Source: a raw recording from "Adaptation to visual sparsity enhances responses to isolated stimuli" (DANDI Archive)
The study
The authors use two-photon imaging of identified motion-vision neurons in the optic lobe of living, head-fixed Drosophila shown light and dark patterns, and ask how the neurons adapt to stimulus sparsity, that is, whether contrast changes are rare and isolated or dense.

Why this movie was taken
It is one of many recordings collected to compare cell types and stimuli; it was not chosen for what it shows and may be uneventful. Mi1 neurons, medulla cells of the ON (brightening) pathway, express GCaMP6f (R19F01 driver; brighter when calcium rises) in a 2-7-day-old female. One optical plane. Top: fluorescence. Bottom: difference from each pixel's median in this clip (grey none, white brighter, black dimmer). The clip is about one minute (0 to 59.29 s, 168 frames, about 0.36 s apart) from 6.9 min into a 10 min recording; times are approximate because the frame rate was inferred. Each frame averages 3 raw frames, background-subtracted and smoothed, so fast changes are blurred. Stimulus identity and timing, and scale, are not recorded. Speckle is photon noise; paired black and white edges may be tissue motion and faint stripes stray stimulus light. Motion and bleaching were not corrected for this clip. The picture may be rotated or mirrored.

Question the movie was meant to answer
Does calcium in Mi1 neurons change during visual stimulation, and if so where, when and in which direction?

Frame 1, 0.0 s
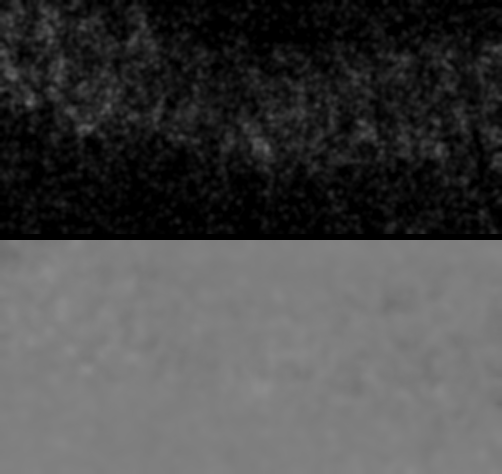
Mi1 neurons carry brightening signals through the fly's medulla. From other work, one Mi1 cell serves each retinotopic column, sending a neurite from the outer cell-body layer down through the neuropil, with arbors mainly in layers M1, M5 and M9–M10. Photoreceptors drive L1, which releases less glutamate when light rises. Mi1 reads that glutamate as inhibition through the chloride channel GluClα, and GABA receptors are also needed for its brightening responses (PMC6845231), so brightening releases Mi1 to depolarise, opening voltage-gated calcium channels, and its cholinergic terminals excite T4, the first direction-selective ON cells. GCaMP6f reports the calcium, with decay over hundreds of milliseconds, so these averaged frames will capture slow or repeated responses better than single brief flickers. The experiment asks whether those responses rescale when contrast changes are rare or dense.

At this moment the Mi1 population looks near its typical calcium level for the clip: the difference image is almost uniformly flat, with only weak mottling close to photon noise. Dim GCaMP6f fluorescence fills a broad band of neuropil, with brighter patches that are probably swellings of arbors from separate columns. Individual cells cannot be separated, and which layer or layers the band spans is not clear. Low resting fluorescence fits GCaMP6f at low calcium, though weak expression could also contribute.

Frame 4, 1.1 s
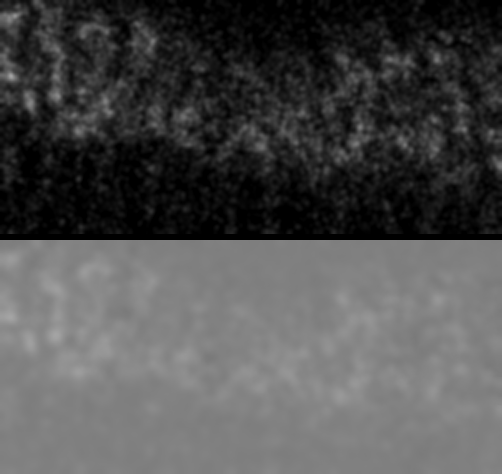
Calcium rises in Mi1 arbors across most of the imaged neuropil, and it does so abruptly. The tissue stays near its typical level through 0.7 s, then GCaMP6f brightens by the next averaged frame, within about 0.4 s. Arbors in many columns rise together, strongest in strands and swellings at one end of the band and along its margin. The cell-poor background stays flat, which argues against stray stimulus light, and the change is almost all positive without paired dark edges, so sideways drift is unlikely; a small focus shift remains possible.

Such near-synchrony probably means that light increased over many columns at once, withdrawing L1's glutamatergic inhibition so that Mi1 cells depolarised in parallel. The stimulus is unrecorded, so this is inference. The patchiness could reflect columns seeing different contrast, or simply denser arbors and stronger GCaMP6f expression. One onset cannot yet say whether the response is transient or sustained.

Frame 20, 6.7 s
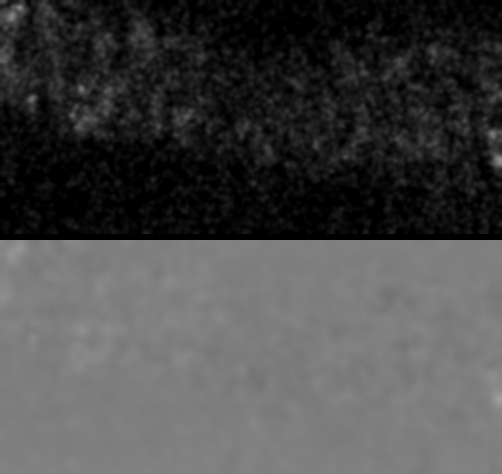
Mi1 calcium does not stay up after the first rise: it falls back and then surges twice more, so the population response is brief and repeatable. The first surge peaks at 1.4 s and GCaMP6f sinks through 2.1 s to a low by 2.8 s. Arbors along the whole band brighten again at 3.2–3.6 s, fall partway by 3.9–4.3 s, and surge a third time at 5.3 s before fading to near typical by 6.7 s. Peaks are alike in size, about three times the fluorescence of the dimmest frames, so the response shows no obvious adaptation over this run. Many of the same strands and marginal swellings brighten each time. That recurrence favours neural activity over a one-off focus shift, and suggests that the patchiness partly reflects fixed arbor density or expression.

The onsets are about two seconds apart, as a repeating change in light over many columns would produce. Probably each brightening suppressed L1's glutamate release and its end restored it, so Mi1 calcium entry slowed and the ion was cleared. Adaptation to steady light could also end each response, and the unrecorded stimulus leaves these unresolved. By 6.7 s only small patches at opposite ends of the band stay clearly elevated, perhaps columns seeing different contrast, though slight tissue movement could contribute.

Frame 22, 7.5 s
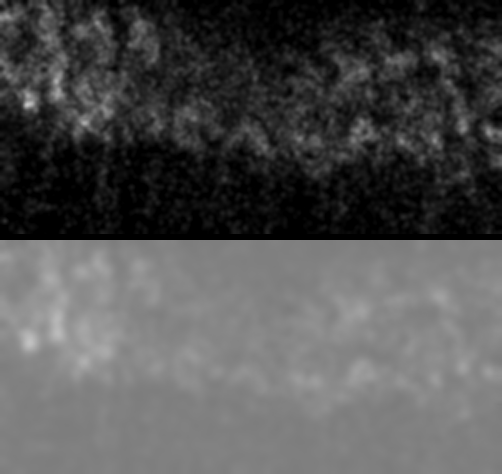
Mi1 calcium surges a fourth time, so the cells recover their responsiveness within about two seconds of the 5.3 s surge. At 7.1 s the arbors sit at typical calcium; by the next averaged frame GCaMP6f is brighter in strands and swellings along nearly the whole band, most strongly at the end that led the earlier rises. The middle columns rise less. The onsets so far, at 1.1, 3.2, 5.3 and 7.5 s, are evenly spaced at about 2.1 s, and the peaks are similar in size. That fits a repeating stimulus better than irregular events, and Mi1 cells of another fly recorded in this study surge at nearly the same interval, although the stimulus remains unknown.

Probably L1's glutamate release dropped over many columns again, disinhibiting Mi1 and reopening calcium channels. Very faint strands also run from the swellings into the darker zone beside the band. They may be Mi1 neurites linking layers, with calcium rising along them, but they are close to noise.

The end patches still raised at 6.7 s had faded by 7.1 s, one to slightly below typical, so tissue movement may explain them better than column-specific contrast.

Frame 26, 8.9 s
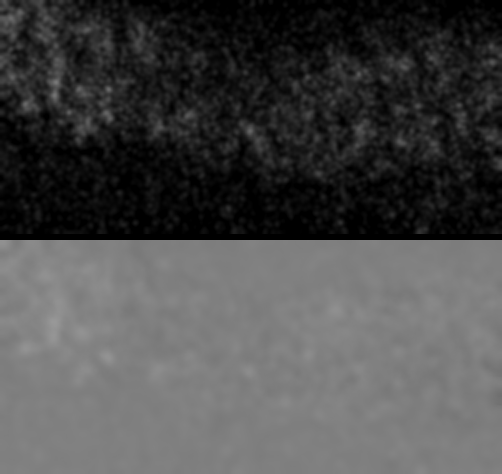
Mi1 calcium falls only partway after the 7.5 s surge, climbs again, then returns almost to typical, so the population can respond twice within about 0.7 s. GCaMP6f dims across much of the band at 7.8 s while the end with the strongest responses stays raised. At 8.2 s the same strands and swellings brighten again, with a modest rise in the middle columns too. The signal is weaker at 8.5 s, and by 8.9 s only faint elevation remains, mostly at that end.

Probably a second brightening withdrew L1's inhibition before calcium had been cleared and the indicator had decayed, so the second response built on the tail of the first. It was about as strong as the first, so there is no obvious adaptation over this pair, although unknown contrasts prevent a firm comparison. A brief focus shift could deepen the dip at 7.8 s, since some swellings change shape slightly.

Faint strands in the darker zone reappear at 8.2 s and fade by 8.9 s, modestly strengthening the case that they are Mi1 neurites.

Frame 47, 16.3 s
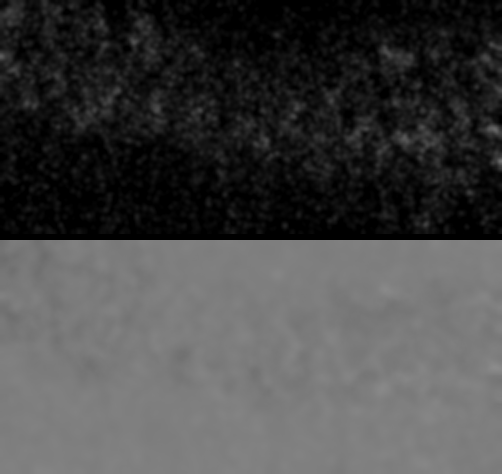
Mi1 calcium surges once more, this time mainly in the columns at the strongly responding end, and then the population goes quiet. At 9.6 s the whole band is near typical; by 9.9 s GCaMP6f has doubled across that end's strands and marginal swellings and in the neighbouring columns, while the rest of the middle stays near typical and the far end shows only a few weak patches. The rise keeps a sharp border, lingers in the outermost arbors at 10.3 s and is gone by about 11 s. The 7.5 s surge ran along nearly the whole band, so fixed expression differences alone explain this poorly. No wider response preceded it, so brightening probably reached only part of the retinotopic map.

From 11.4 to 16.3 s the arbors stay at or slightly below typical calcium without a population surge. This probably reflects a pause in brightening, or darkness keeping L1's glutamatergic inhibition high. The small deficit may be simply rest, since the median includes active periods, and does not demonstrate hyperpolarisation. Small bright patches at the far end at 16.3 s are too weak to separate from movement.

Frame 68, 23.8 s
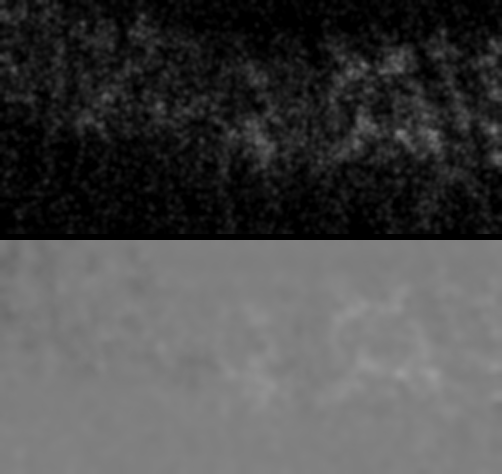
Mi1 calcium now rises in a different set of columns: the middle of the band and the far end respond in turn while the end that led the earlier surges stays at or slightly below typical. Apart from a faint far-end rise around 17 s, the quiet lasts until about 19 s. Far-end swellings then brighten from 19.2 to 20.9 s, in positions that shift from frame to frame, and again at 22.0 s together with a small middle cluster. That middle cluster rises on its own at 23.1 s, to about three times its resting level, and by 23.8 s it and a broader far-end cluster are both raised. Within the far-end columns, swellings at the shallow and deep margins of the band rise together, as two arbor levels of the same Mi1 cells would.

This near-reversal of the 9.9 s pattern strengthens the case that columns respond to local light. Fixed differences in arbor density or expression cannot explain which end leads. Probably small, separate brightenings crossed different parts of the retinotopic map, relieving L1's inhibition a few columns at a time. The tissue is displaced slightly during this stretch, so a small tilt could contribute, but the switching between clusters makes calcium entry likelier.

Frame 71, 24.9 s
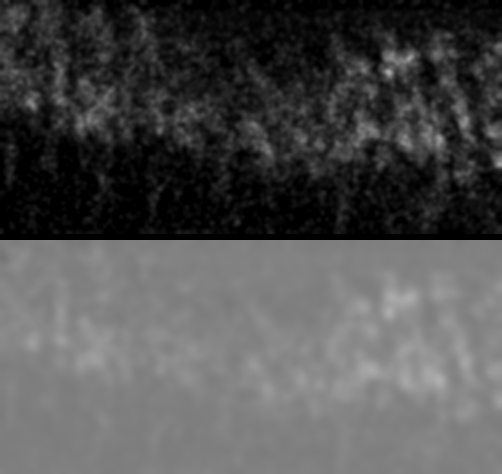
Mi1 calcium first concentrates at the far end of the band, then rises across nearly the whole population. At 24.1 s the far-end swellings brighten further while the middle cluster fades, so the two clusters seen at 23.8 s follow separate time courses. The far end falls partway by 24.5 s, then GCaMP6f jumps by 24.9 s in both end groups, more weakly between them. The end that led the earlier surges goes from slightly below typical to clearly raised within one averaged frame, so its columns were quiet but still responsive.

Probably brightening was local at first, then reached many columns, withdrawing L1's inhibition broadly. The far end may now be strongest because new calcium entry adds to the tail of its earlier response, or because contrast was higher there. Arbors look sharper at 24.9 s, so a small focus shift may contribute, but the cell-poor background stays flat. Faint strands in the darker zone return with this surge, again fitting Mi1 neurites.

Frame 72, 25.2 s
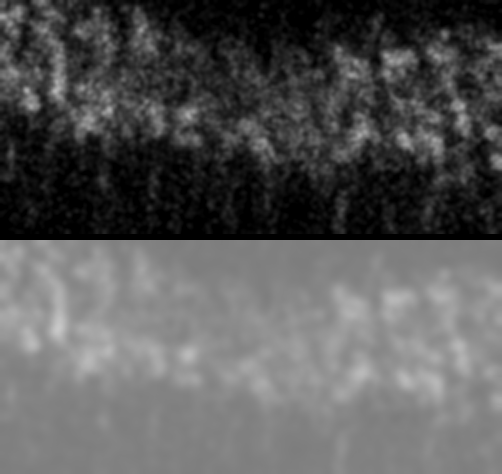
Mi1 calcium keeps climbing in every part of the band, fastest at the end that led the earlier surges, which now draws level with the far end. Between 24.9 and 25.2 s, GCaMP6f brightens by about 80% at the leading end, most in one columnar strand and the marginal swellings, by about 55% in the middle and by about 30% at the far end. Nearly all arbors rise, so the whole population is active and still taking in calcium, but at different rates.

Probably brightening reached the leading-end columns later, or drove them harder, so L1's inhibition was withdrawn there while the far end was adding to calcium left from its earlier local response. A stimulus moving across the retinotopic map could produce this lag, but so could separate local events, or one onset partway through the previous averaged frame with different starting calcium levels.

Several faint strands in the darker zone brighten sharply with this rise, to about three times their quiet level, which strengthens their reading as Mi1 neurites. Some swellings change outline, so slight movement may contribute.

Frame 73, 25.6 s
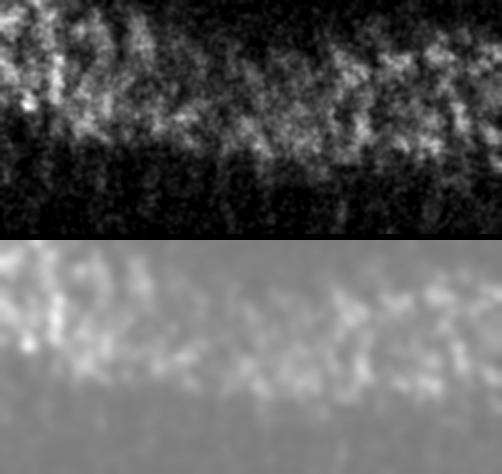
Calcium entry into Mi1 arbors still outpaces clearance along the band, most strongly at the end that led the earlier surges, so these columns overtake the far end and become the most active. GCaMP6f brightens there for a third successive frame, by about 45%, most in the columnar strand, the swelling at its margin and the outermost arbors. The middle gains about 25% and the far end about 17%, with only a minority of far-end swellings level or dimmer.

From other work, GCaMP6f nears its peak within a few hundred milliseconds of a brief calcium pulse. A rise continuing from 24.9 to 25.6 s therefore weakens my earlier idea of one onset caught partway through a frame. Probably light stayed raised or brightened again over many columns, keeping L1's inhibition low, with the strongest drive at the leading end. A moving stimulus remains possible, but separate local events fit equally well.

The faint presumed neurites do not follow this rise, so they add no support here. Several swellings change outline, so a small focus shift may exaggerate the gain.

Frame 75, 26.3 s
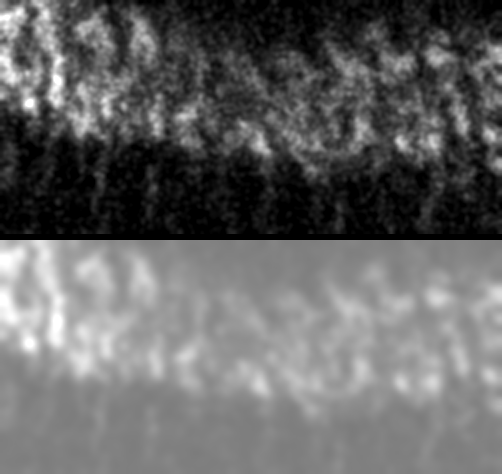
Mi1 calcium pauses and then rises again across the whole population, so the arbors at the end that led the earlier surges reach the highest level of this episode so far. GCaMP6f there holds roughly level at 25.9 s, while the middle and far end dim by about an eighth. By 26.3 s all parts of the band climb together: the leading end by about 36%, most in the columnar strand, the marginal swellings and the outer arbors, the middle by about 33% and the far end by about 25%.

The plateau followed by a step suggests renewed drive rather than the slow peak of one response. Because nearly every column takes part, light probably rose again over most of the map, cutting L1's glutamate release and letting calcium outrun clearance before the earlier rise had decayed.

The faint strands in the darker zone return with this rise, several aligned with active columns, which strengthens their reading as Mi1 neurites. Arbors and strands also look sharper and the tissue sits slightly displaced at 25.9 s, so movement could deepen the dip and exaggerate the step.

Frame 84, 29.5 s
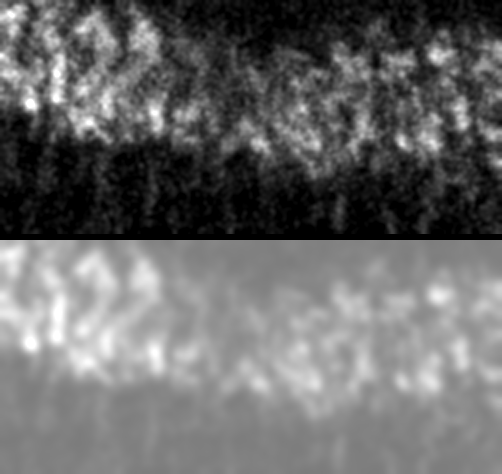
Mi1 calcium now stays raised instead of collapsing within a second as the early surges did, so these arbors have been elevated for about 4.5 s since 24.9 s, and at 29.5 s they are roughly twice as bright as at the early peaks. GCaMP6f sags modestly at 27.0–27.3 s without nearing typical, recovers by 28.0 s, dips briefly at 28.4 s and climbs again through 28.8–29.5 s. By 29.5 s the outermost arbors at the leading end have only regained about their 26.3 s level, while neighbouring columns inward, the middle and the far end exceed theirs. My early description of the response as brief therefore does not hold for this episode.

GCaMP6f decay alone cannot hold this plateau, so calcium entry probably continues. Frequent brightenings could fuse into it, with L1's inhibition repeatedly withdrawn before calcium clears; steady light with incomplete adaptation could also sustain it, and in other recordings Mi1 answers a long flash with a transient and then a sustained plateau (PMC13211874). The redistribution between columns favours ongoing local drive, but a lasting focus shift could contribute to the raised baseline.

The presumed neurites stay faintly visible throughout and strengthen slowly, as expected if calcium is also raised along them.

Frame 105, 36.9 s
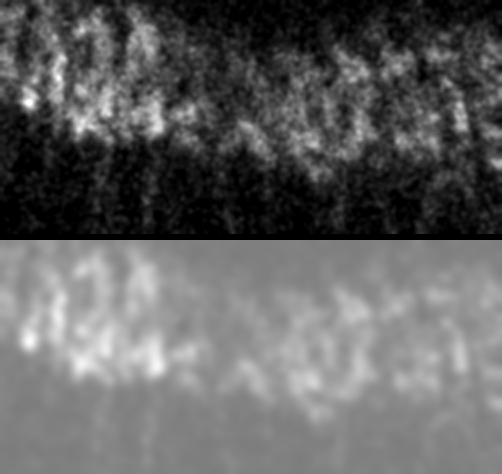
Mi1 calcium stays high through 36.6 s and is still well above typical at 36.9 s, so this episode has lasted about 12 s. GCaMP6f keeps climbing until 31.6 s, when both ends and the middle reach seven to nine times their resting fluorescence, then wavers with a short dip at 33.0 s and a second high at 35.1 s. The outermost arbors at the leading end lose about a quarter of their signal by 35.9 s while neighbouring columns inward hold, and at 36.9 s the whole band drops by about a sixth to a fifth, leaving bright marginal swellings in those inward columns.

From other work, Mi1 answers a single long flash with an early peak and then a lower plateau (PMC13211874). A climb lasting nearly seven seconds fits that poorly, so dense, repeated brightening that keeps suppressing L1's glutamate release is likelier than one step of light. The wavering is largely shared between columns, as common drive would produce, although slight focus changes could also be shared. The late decline could mean fewer brightenings over some columns, or adaptation.

The presumed neurites are clearest from about 31 to 36.6 s, running continuously from marginal swellings before weakening at 36.9 s. They leave the band on one side only, which would suit terminal arbors in M9–M10 fed by neurites from outer layers, though that is a guess.

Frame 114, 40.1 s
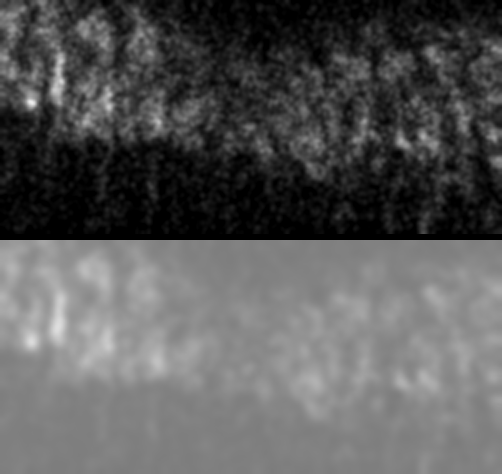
Mi1 calcium recovers from the 36.9 s dip, holds high for about two seconds, then drops abruptly across nearly the whole population. GCaMP6f sags further at 37.6 s, climbs again by 38.0 s and peaks at 38.3 s in the outermost leading-end arbors, the ones that had lost most. This weakens my suggestion that adaptation was ending the episode, since those columns were still responsive. Activity stays high through 39.8 s, then every region loses about a third or more of its fluorescence in a single averaged frame, leaving a little over half of its rise above rest. The columnar strand at the leading end dims least.

A fall this fast and widespread probably means calcium entry stopped or slowed in many columns together, as darkening or a pause in brightening restored L1's glutamatergic inhibition. The remaining signal could be uncleared calcium and indicator decay. The columnar strand stays sharp, so focus loss alone is an unlikely cause. The presumed neurites strengthen with the recovery and weaken with the fall, again fitting Mi1 processes.

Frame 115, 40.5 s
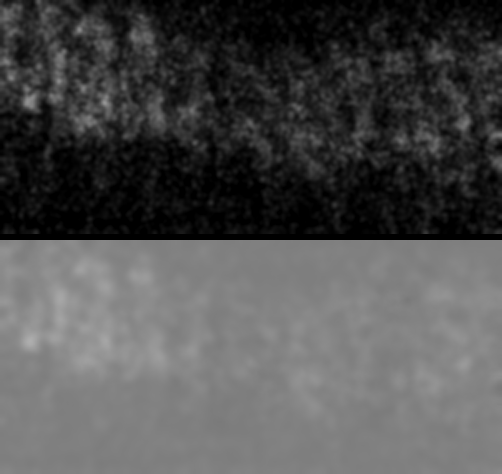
Mi1 calcium keeps draining after the abrupt drop at 40.1 s, with no sign of renewed entry across the population. GCaMP6f dims everywhere in the band, and the rise above rest halves again to about a quarter of its 39.8 s size. The columnar strand at the leading end, which had held out best, now falls most and becomes similar to its brightest neighbours. The leading-end arbors remain clearly above typical, while the middle and far end are only a little above it.

The excess has roughly halved in each of two successive averaged frames, a half-time near 0.4 s. That fits GCaMP6f decay, with pumps clearing calcium while L1's restored glutamate release probably keeps Mi1 channels closed. The strand's delay could mean that its column received the last brightening, or that it simply started from a higher level. Its edges also soften, so a slight focus shift may exaggerate its fall.

The presumed neurites lose a third of their signal along with the arbors but remain above their quiet level, which fits falling calcium but could also reflect focus.

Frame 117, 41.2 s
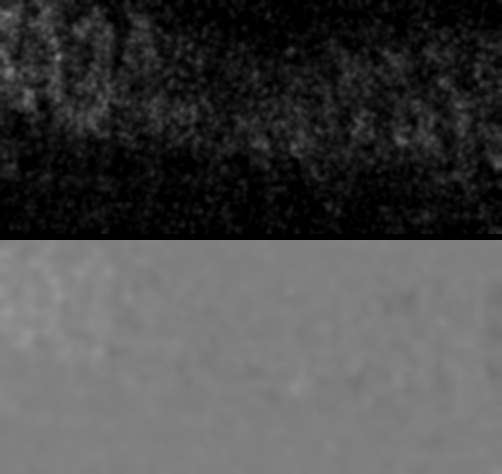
Mi1 calcium finishes draining, returning the population almost to typical about 1.4 s after the plateau began to collapse and ending an episode of roughly 15 s. GCaMP6f dims through the leading-end arbors at 40.8 s and again at 41.2 s, leaving a faint elevation there. The middle and far end are flat, apart from small patches on either side of typical that are close to noise.

The absence of rebound suggests that little calcium entered over this interval, probably because L1's glutamatergic inhibition was restored and pumps cleared the remainder. Indicator decay would stretch this tail, so calcium itself may have fallen sooner. The leading end finishes last: its outermost arbors keep about a fifth of their excess at 41.2 s, when the middle and far end keep about a twentieth, so it may have received the latest drive or cleared calcium more slowly.

The columnar strand still stands out at 40.8 s, but it keeps dimming in step with its neighbours, and by 41.2 s it too has nearly faded. The presumed neurites are no longer distinguishable from their quiet level.

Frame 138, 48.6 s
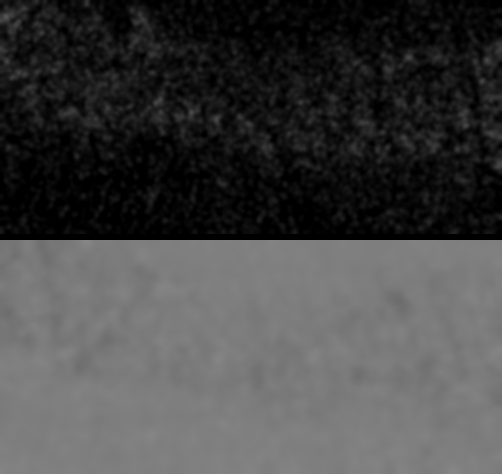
Mi1 neurons rest through this interval, with calcium settled at or slightly below typical in every sampled frame from 43.7 to 48.6 s. The last elevation, in the outermost leading-end arbors, is nearly gone by 42.6 s, and GCaMP6f then only flickers near photon noise. The presumed neurites stay indistinguishable from noise, as expected if they too are at low calcium.

Probably no strong brightening reaches these columns, so L1's glutamatergic inhibition holds Mi1's calcium channels mostly closed, though brief responses between samples could be missed. The quiet also suggests that the long plateau depended on external drive, since the network does not keep itself active.

The slight deficit falls mainly on arbors that responded strongly, including a far-end patch that stays low in several frames. That fits a median raised by the active episodes more simply than active suppression, although a post-response undershoot, bleaching or a small focus shift could add to it.

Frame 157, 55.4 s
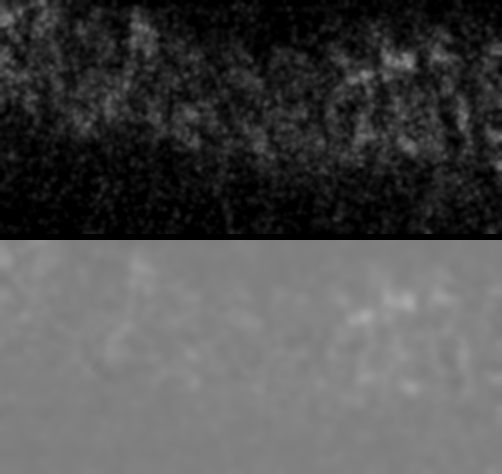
Mi1 calcium rises again after roughly 13 s of rest, so the neurons have kept their responsiveness through the long plateau and the quiet that followed. Arbors stay at or slightly below typical from 48.6 to 54.7 s, then GCaMP6f roughly doubles along the whole band within one averaged frame, by 55.0 s. By 55.4 s a cluster of marginal swellings at the far end has climbed further, to about four times rest, while the middle and most of the leading end hold their new level.

Probably light increased over nearly all columns, lowering L1's glutamate release and letting calcium into disinhibited Mi1 arbors, and a local brightening then added to this in the far-end cluster. The common step is smaller than the early surges, which reached about three times rest, so the change in light may have been weaker.

A swelling that sat below typical at 48.6 s is now among the brightest, which supports reading its deficit as rest below a median raised by activity, rather than lasting bleaching. Arbors look sharper, so a focus shift may contribute, but the cell-poor background stays nearly flat. The presumed neurites rise only slightly.

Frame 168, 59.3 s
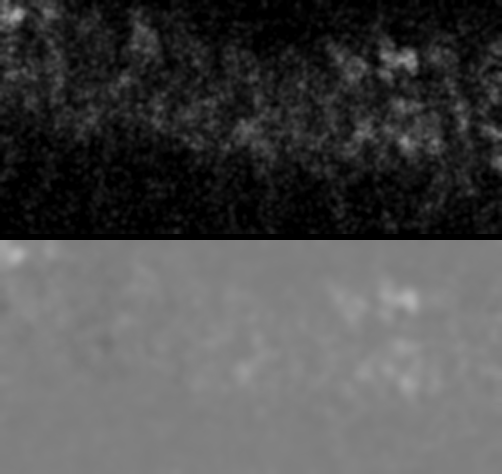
Mi1 calcium does not return to rest after the 55.0 s step: the band stays at roughly one and a half to two and a half times its resting fluorescence to the end, with local responses moving between columns on top. The leading end and near middle sag soon after the step, but the far end holds until about 57.5 s. At 56.4–57.2 s GCaMP6f brightens in a strand just inward of the first cluster, at both the shallow and deep margins of the band. A middle cluster follows at 57.5–57.9 s, the outermost leading-end arbors brighten at 57.9 s, and the whole band dips at 58.2 s without reaching rest. By 59.3 s the original cluster rises again, also at both depths, with a small strong focus at the opposite end.

A raised level under shifting local peaks probably combines a lasting gain in light over many columns with brightenings that relieve L1's inhibition a few columns at a time. A sustained phase is known for Mi1 in other recordings (PMC13211874), but frequent weak events could also fuse into it. Calcium stays far below the long plateau, so the drive is probably weaker or sparser. Swellings at two depths that rise together could be two arbor levels of the same Mi1 cells. Small focus shifts could exaggerate these modest changes, but switching between neighbouring columns favours local calcium entry.

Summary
Mi1 neurons relay brightening from L1 to T4. From other work, light lowers L1's glutamate release, which frees Mi1 from inhibition so that it depolarises and calcium enters; GABAergic inhibition is also needed for this response (PMC6845231). GCaMP6f reports that calcium with some lag. Here the population started near typical calcium, then surged about every two seconds, with onsets at 1.1, 3.2, 5.3 and 7.5 s, an extra rise at 8.2 s and a last surge at 9.9 s. The earlier surges spanned the band and reached about three times resting fluorescence; that at 9.9 s was confined mainly to one end. After a quiet period (11.4 to about 19 s) small groups of far-end and middle columns rose in turn between 19.2 and 24.5 s. Nearly all columns joined by 24.9 s, climbed until 31.6 s to seven to nine times rest, and stayed high until 39.8 s. Calcium then fell with a half-time near 0.4 s, almost to typical by 41.2 s. Rest followed until 54.7 s. At 55.0 s the whole band doubled and stayed raised to the end, with local responses on top. Probably dense brightening kept calcium entering during the plateau, while isolated events let pumps clear it between responses.

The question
Partly answered. Mi1 calcium clearly changes, and almost always as a rise above rest followed by a return. Rises occur in arbors throughout the imaged band: broadly in the surges from 1.1 to 8.5 s, at 24.9–39.8 s and at 55.0 s, mainly at one end at 9.9 s, and in local clusters at 19.2–24.5 s and 55.4–59.3 s. The 25.6 s frame shows the plateau building, 40.5 s its decay, and 0.0 and 16.3 s low activity. The small deficits at rest do not show active suppression, because the median includes active periods. The movie cannot show that light caused these rises, or whether responses adapt to sparsity, because stimulus identity and timing are unrecorded. The two-second spacing of the early surges, seen also in another fly, makes a repeating stimulus likely.

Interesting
First, columns change rank: one end led early, the far end and middle led from 19.2 to 24.5 s, and small clusters took turns at 55.4–59.3 s. Local light could explain this, as could column-specific gain. I am fairly confident of the switching but not of its cause. Mapping each column's receptive field and aligning responses to stimulus frames would test it.

Second, the 15 s plateau climbed for almost seven seconds, wavered largely in step across columns, and then fell in all of them together. Mi1's known response to one long flash peaks early (PMC13211874), so fused brief responses seem likelier than a single step of light; the timing is clear, the mechanism uncertain. Faster imaging of Mi1 calcium alongside L1 glutamate release, with sparse, dense and steady light, would separate these.

Third, swellings at the shallow and deep margins of the same column rose together during the local events, and faint strands on one side of the band strengthened with the plateau. They may be arbors and neurites of the same Mi1 cells; confidence is moderate, since focus shifts could contribute. Sparse single-cell labelling with a structural marker and volumetric imaging would test this.

